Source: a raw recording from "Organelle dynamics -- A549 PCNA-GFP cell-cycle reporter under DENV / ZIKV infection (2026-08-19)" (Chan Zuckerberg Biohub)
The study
Live A549 human lung adenocarcinoma cells, endogenously tagged with PCNA-GFP, were left uninfected (well B2) or infected with dengue (B3) or Zika virus (B4) at MOI 5, 25 fields each, one well per condition. Seeding was 70,000 cells per well. They were imaged in 3D on the mantis label-free and light-sheet microscope.

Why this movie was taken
It is one field of a systematic collection following the cell-cycle reporter and label-free cell structure during infection; it was not chosen for what it shows. Left: PCNA-GFP (white), a reporter of DNA replication foci in S phase. Right: phase of the same field, one plane. No channel reports which cells are infected, and the virtual-stain channels are not shown. 67 frames, 30 min apart, 5 to 38 h after infection; virus was added before filming. 0.227 µm per pixel. Fluorescence is a projection that may not span the cells' whole depth, reduced in size, gamma 0.55, fixed contrast; the brightest parts can saturate. No correction for bleaching, drift or focus. Fields of one well can overlap, so they are not independent replicates.

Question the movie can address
How do PCNA signal and pattern, cell division, and cell shape and number behave over time in a dengue-exposed culture, and does this differ from the uninfected and Zika wells?

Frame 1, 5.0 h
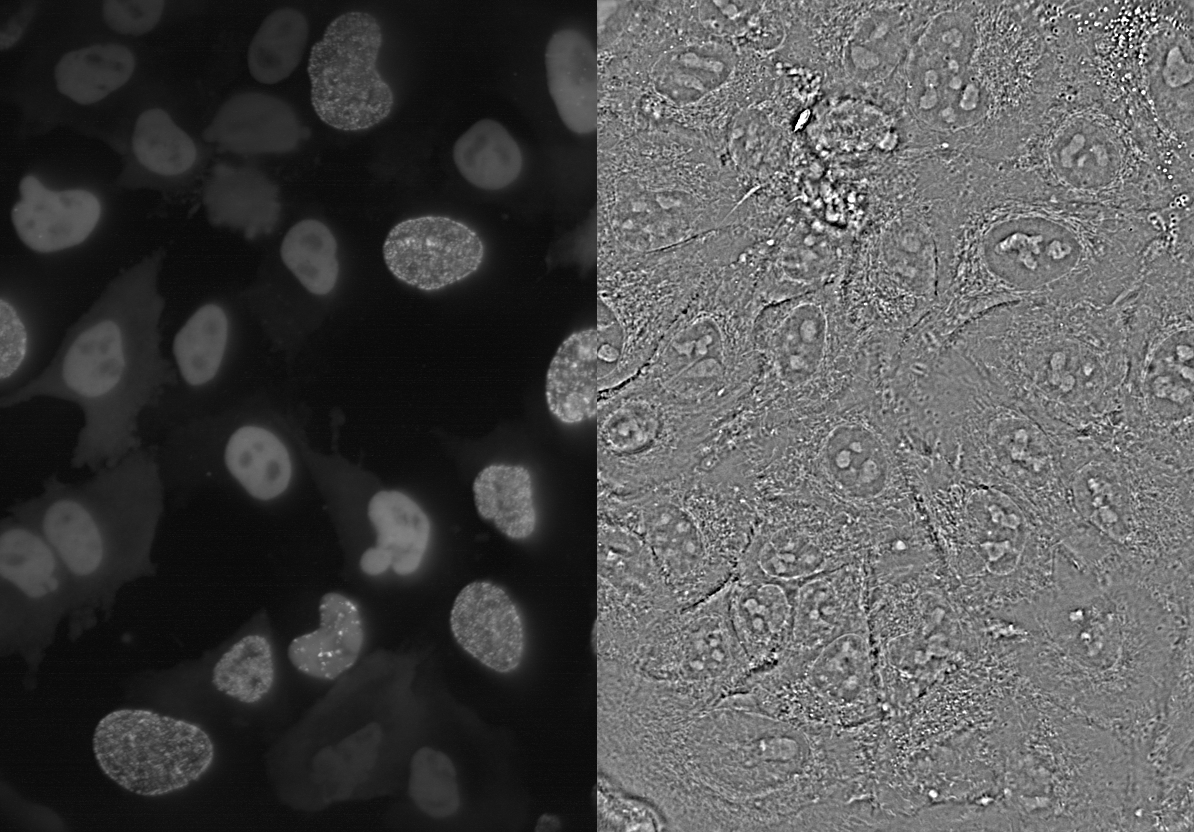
These A549 epithelial cells are cycling out of step with one another, and PCNA shows roughly where each one is in its cycle. PCNA is a ring-shaped clamp that holds polymerases on DNA. It gathers into foci where replication forks are active and is otherwise diffuse in the nucleoplasm in G1 and G2, which a single frame cannot separate. About nine nuclei carry foci and so are in S phase. Most have fine, scattered foci, as in early S. One also has foci along the nuclear rim and in internal clusters, suggesting mid S, and one lobed nucleus has a few large spots, as in late S. The other nuclei are evenly filled except for nucleoli, which exclude PCNA and stand out in phase. Some cells also have faint cytoplasmic PCNA.

Dengue is an RNA virus known to replicate on ER membranes in the cytoplasm, so any effect on PCNA would probably be indirect, through cell-cycle control, stress or death. At 5 h the sheet is mostly flat and spread. Near the top, two adjoining cells are granular and blebbed, with ragged PCNA spread through each and no nuclear outline. They are most likely daughters that have just divided and not yet rebuilt nuclei, though dying cells could look similar. The film can now test whether S phase and division continue.

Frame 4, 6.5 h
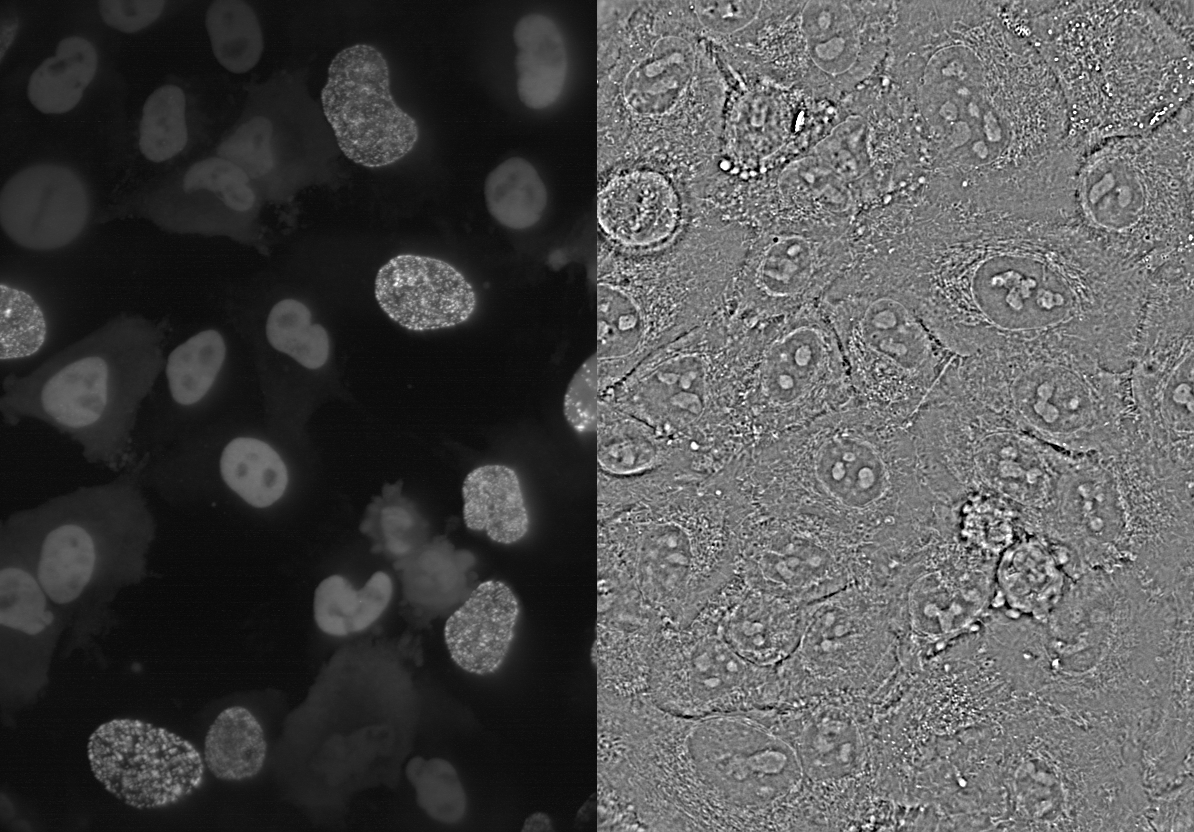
The culture is still replicating DNA and dividing. The cell with the bright, bulging nucleus was evenly filled with PCNA at 5.0 h, evidently in G2. By 5.5 h it has rounded up with PCNA throughout the cell, as expected once the nuclear envelope breaks down. It elongates at 6.0 h and is two blebbing daughters by 6.5 h, where PCNA is starting to concentrate again, probably by import into re-forming nuclei. A second cell, with a similarly even nucleus, is now round with a dark bar across its diffuse PCNA, most likely a metaphase plate of chromosomes, which PCNA is not bound to.

The late-S cell loses its spots by 5.5 h, marking entry into G2, and the nucleus at the field's edge shifts to fewer, larger foci, as in late S.

The two ragged cells near the top regain PCNA-filled nuclei and respread, confirming that they were newborn daughters. So far nothing indicates a cell-cycle block, though infected cells cannot be identified.

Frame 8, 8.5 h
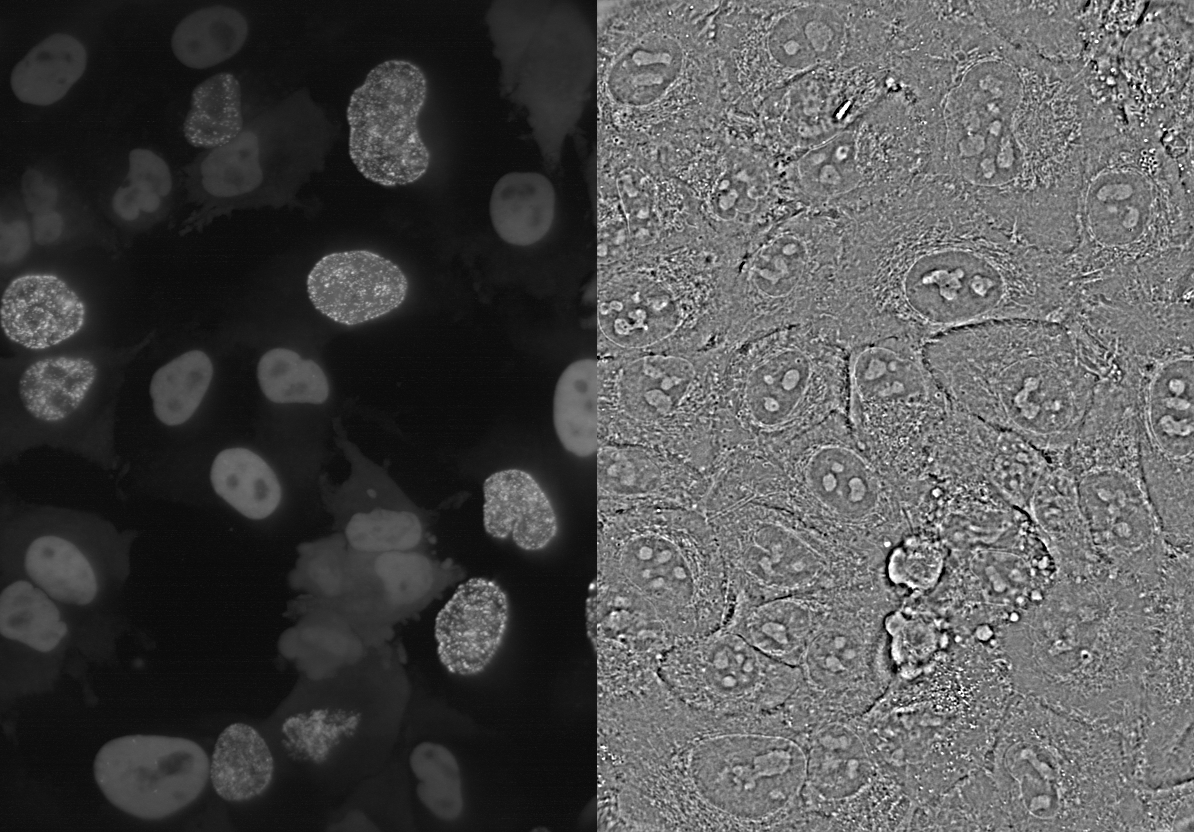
The culture is moving through every cell-cycle transition PCNA can report. Three cells enter S: nuclei that were diffuse, or barely brighter than the cytoplasm, gain foci from about 7.5 h as PCNA loads at newly active forks. Two of them began with marked cytoplasmic PCNA, also seen in newborn daughters, so this haze may mark cells in G1.

At the other end, the large nucleus near the lower edge gathers PCNA into a few big spots by 7.5 h, then is evenly filled at 8.0 h: late-replicating chromatin is finished and the clamps have come off, so it enters G2. The edge nucleus did the same by 7.0 h.

The suspected metaphase cell does divide, confirming that reading. Two more cells round up and each split within about an hour. One is the notched cell that unloaded its late-S spots at 5.5 h; it releases its PCNA by 7.5 h, so its G2 lasted about 2 h. The earlier daughters now have PCNA-filled nuclei. At 8.5 h neither replication nor mitosis looks blocked, though these cells may not be infected.

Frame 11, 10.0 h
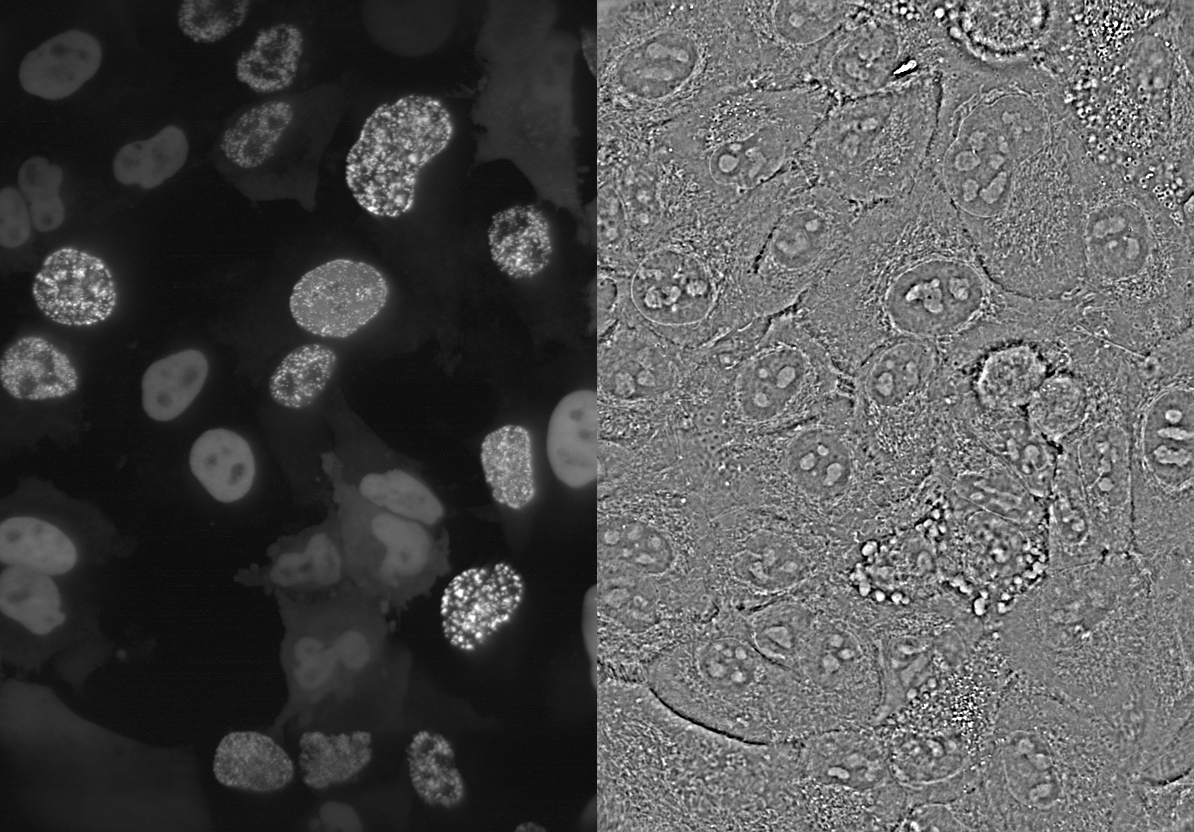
S-phase entry continues, and at least five previously diffuse nuclei gain PCNA foci, so they were in G1 rather than G2. The change can be abrupt: one is evenly filled at 9.5 h but densely speckled by 10.0 h, with darker nucleoplasm between foci, as expected when free PCNA is loaded at many newly fired origins. The notched nucleus takes about an hour. Elsewhere, foci coarsen into fewer, larger sites in an ongoing S-phase cell, marking progress toward late S.

The large nucleus that entered G2 at 8.0 h is no longer distinct by 10.0 h. Faint PCNA spreads across a wide area there, probably after nuclear envelope breakdown. Another cell retracts, rounds and splits within about an hour with almost no PCNA signal, so PCNA counts miss some cells.

One cell keeps cytoplasmic PCNA after entering S, weakening my suggestion that this haze marks G1. Recent daughters are rebuilding nuclei. No arrest is apparent; infection status remains unknown.

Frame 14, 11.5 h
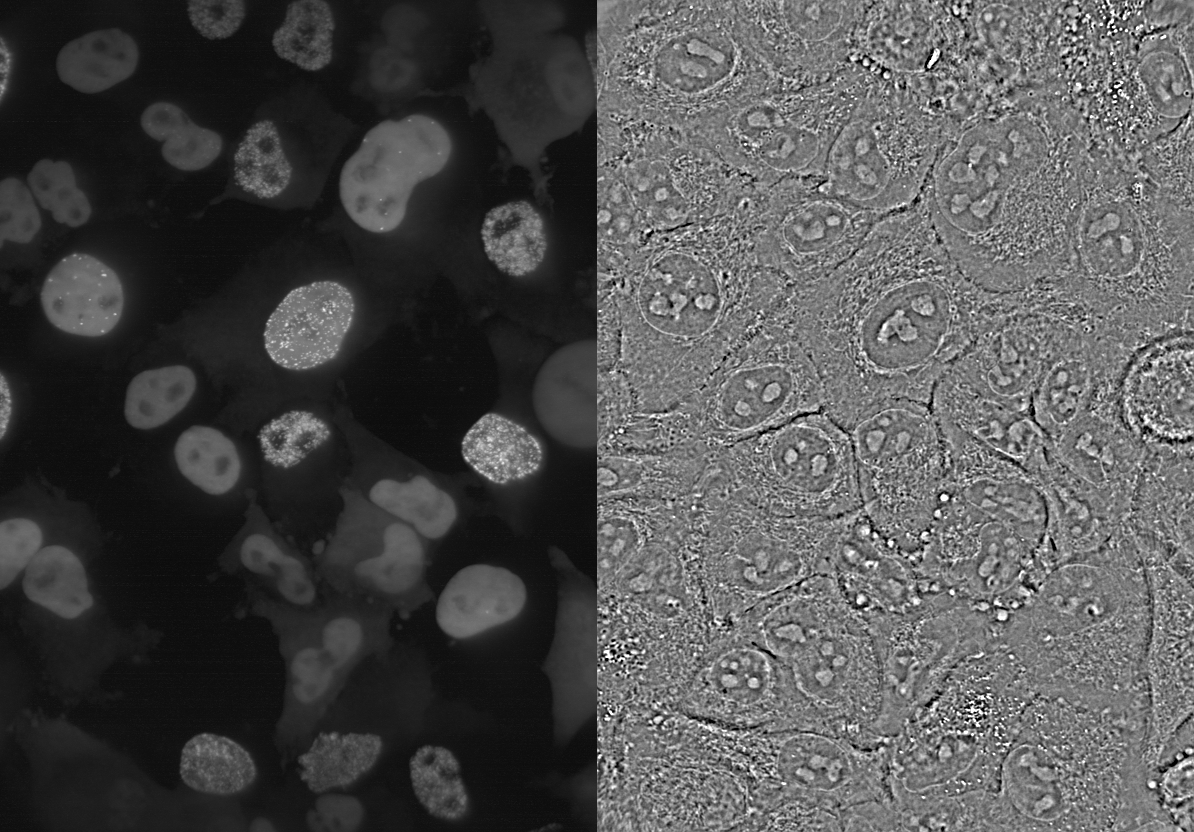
Three cells finish replicating their DNA and enter G2. Each gathers PCNA into coarse foci, then loses nearly all of them within one 30-min step: the large bean-shaped nucleus and the one below it by 11.0 h, the round nucleus by 11.5 h. The nucleoplasm fills evenly again and nucleoli reappear as dark holes, as expected when the last forks finish and clamps are unloaded. The few points left are probably the last replicating sites. The large oval nucleus, by contrast, keeps fine foci against much free PCNA, so it is still in S.

Cells are also leaving G2. The edge cell, apparently the one that left S by 7.0 h, is round at 11.5 h with dim PCNA spread through it, giving a G2 of about 4 h. The large lower cell rounds by 10.5 h around a chromosome-like bar, supporting envelope breakdown near 10.0 h and a G2 of only about 2 h. By 11.0 h a cleft separates two flattening bodies, so it has probably divided. The low-PCNA pair has respread. Replication and mitotic entry thus continue at 11.5 h, in cells of unknown infection status.

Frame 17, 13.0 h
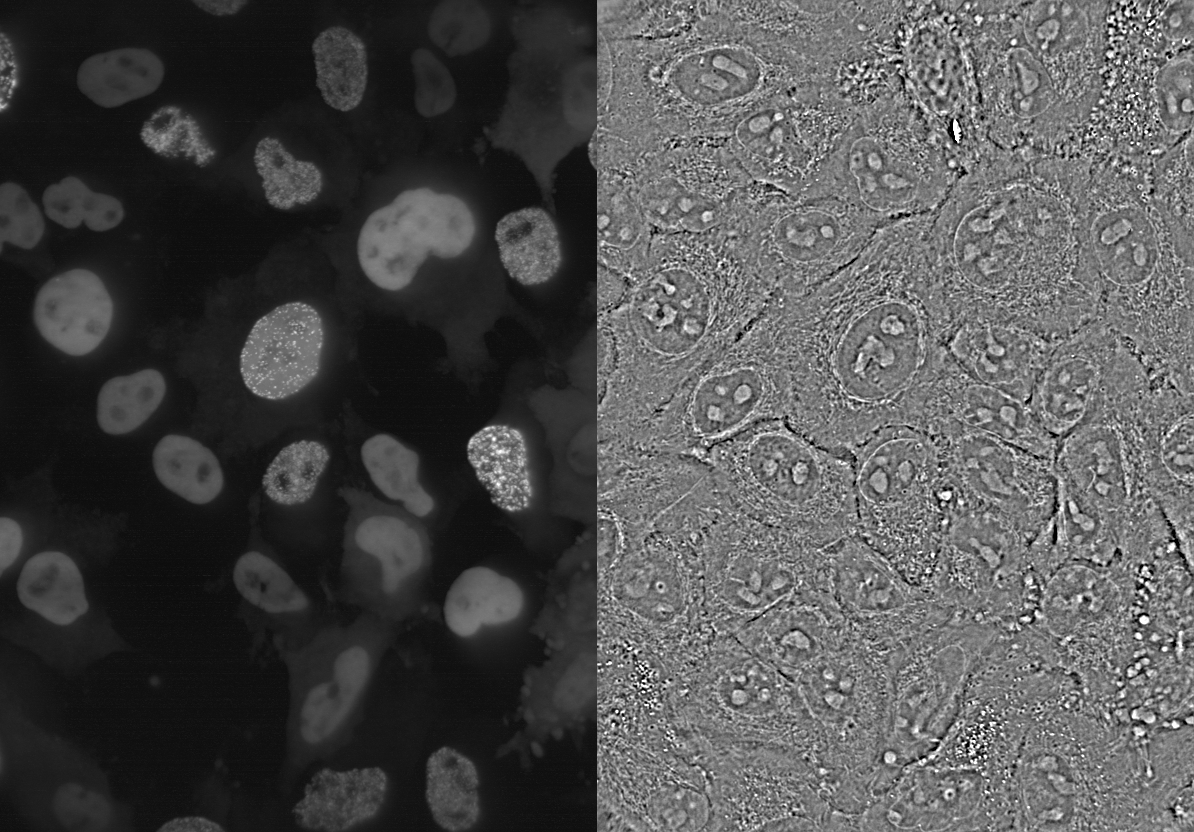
S phase and mitosis both run to completion in this interval. The round edge cell, whose diffuse PCNA was crossed by a faint dark bar at 11.5 h, probably its metaphase plate, has split by 12.0 h and its daughters then flatten. That supports the roughly 4 h G2 estimate. Below it, a second cell is rounded at 12.0 h and respreads with blebs and a faint nucleus, probably after dividing too, though the field edge cuts it off.

The large bean-shaped and round nuclei lose their last PCNA points by about 12.5 h, supporting the idea that these were the final replicating sites. The bilobed nucleus leaves G1: evenly filled at 11.5 h, it has foci by 12.0 h and stronger clusters afterward. The S-phase nucleus nearest the dividing edge cell gathers PCNA into brighter, coarser foci, some ringing a nucleolus by 12.5 h, suggesting mid S. The large oval nucleus is still replicating.

No arrest is visible, though infection status remains unknown.

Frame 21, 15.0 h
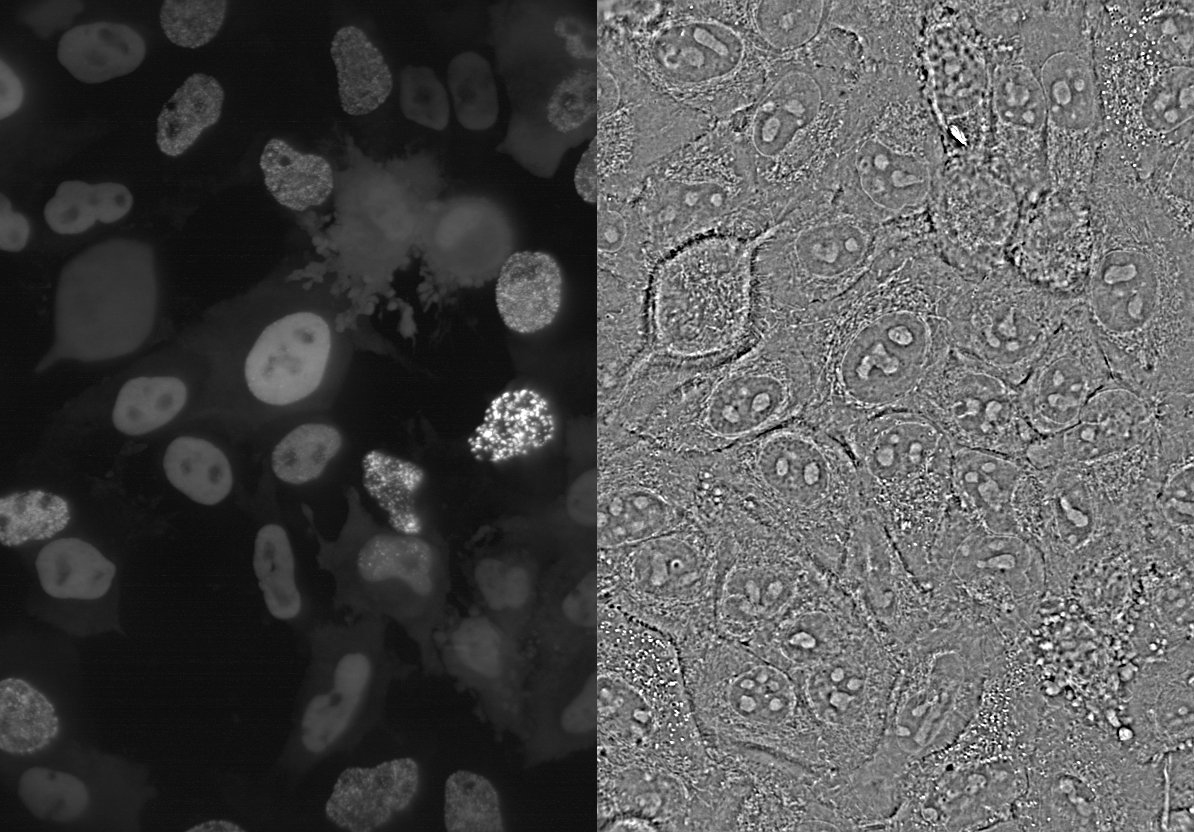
Three cells enter mitosis in this interval, and G2 length clearly varies. The large bean-shaped nucleus, in G2 from about 11.0 h, has broken down by 13.5 h, leaving PCNA spread through a rounding cell. By 14.5 h that cell has split, and by 15.0 h its daughters bleb and respread while at least one re-forms a nucleus. The now notched nucleus below it, also in G2 from 11.0 h, disperses by 14.0 h and its cell divides by 14.5 h. The large round nucleus, in G2 from 11.5 h, releases its PCNA only at 15.0 h. G2 thus takes roughly 2.5 to 3.5 h here, against 2 to 4 h in earlier cells.

The large oval nucleus finally completes S: its sharp foci persist to 14.0 h and are nearly all gone by 14.5 h, so it replicated for more than 9 h. Two adjacent nuclei, diffuse at 14.5 h, gain foci together by 15.0 h. They are sisters from the first division, born by 6.5 h, so both spent about 8.5 h in G1. One still has cytoplasmic PCNA, again showing that this haze is not specific to G1.

Replication and division continue at 15 h, though infection status is unknown.

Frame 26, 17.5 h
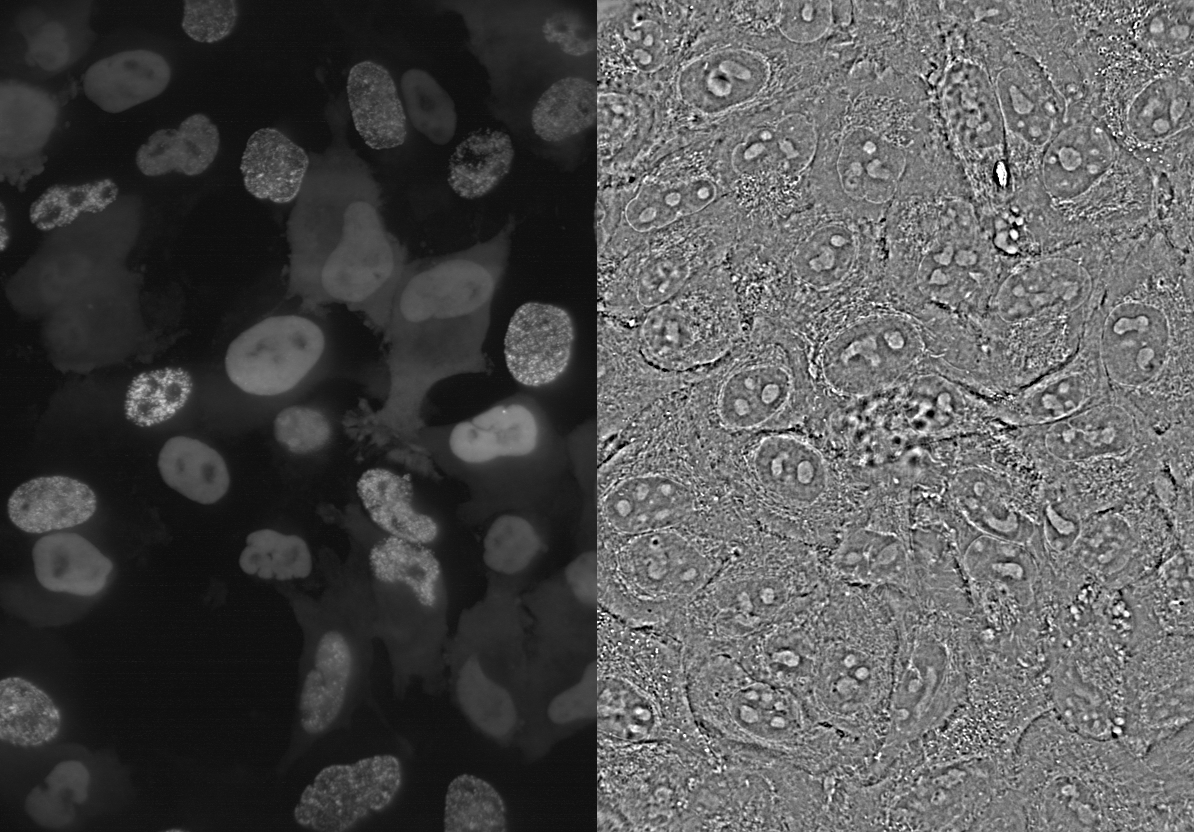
The culture still cycles, but one replicating cell may now be dying. The nucleus below the large oval G2 nucleus has S-phase foci until 17.0 h. By 17.5 h it is small and round with blurred PCNA, and its cell is a vacuolated, refractile patch in phase. Mitosis is unlikely straight from S phase, so this is probably early death, though nothing ties it to dengue and detachment could look similar.

Elsewhere, the brightest late-S nucleus merges its foci into larger clusters by 15.5 h and has unloaded all but a few points by 16.0 h, entering G2. The large round cell that released its PCNA at 15.0 h divides by 16.0 h, and its daughters flatten with very dim nuclei. The bean cell's two daughters have both re-formed nuclei, with PCNA still in the cytoplasm.

At least four diffuse nuclei gain foci, including the trilobed one by 16.0 h, so S-phase entry continues.

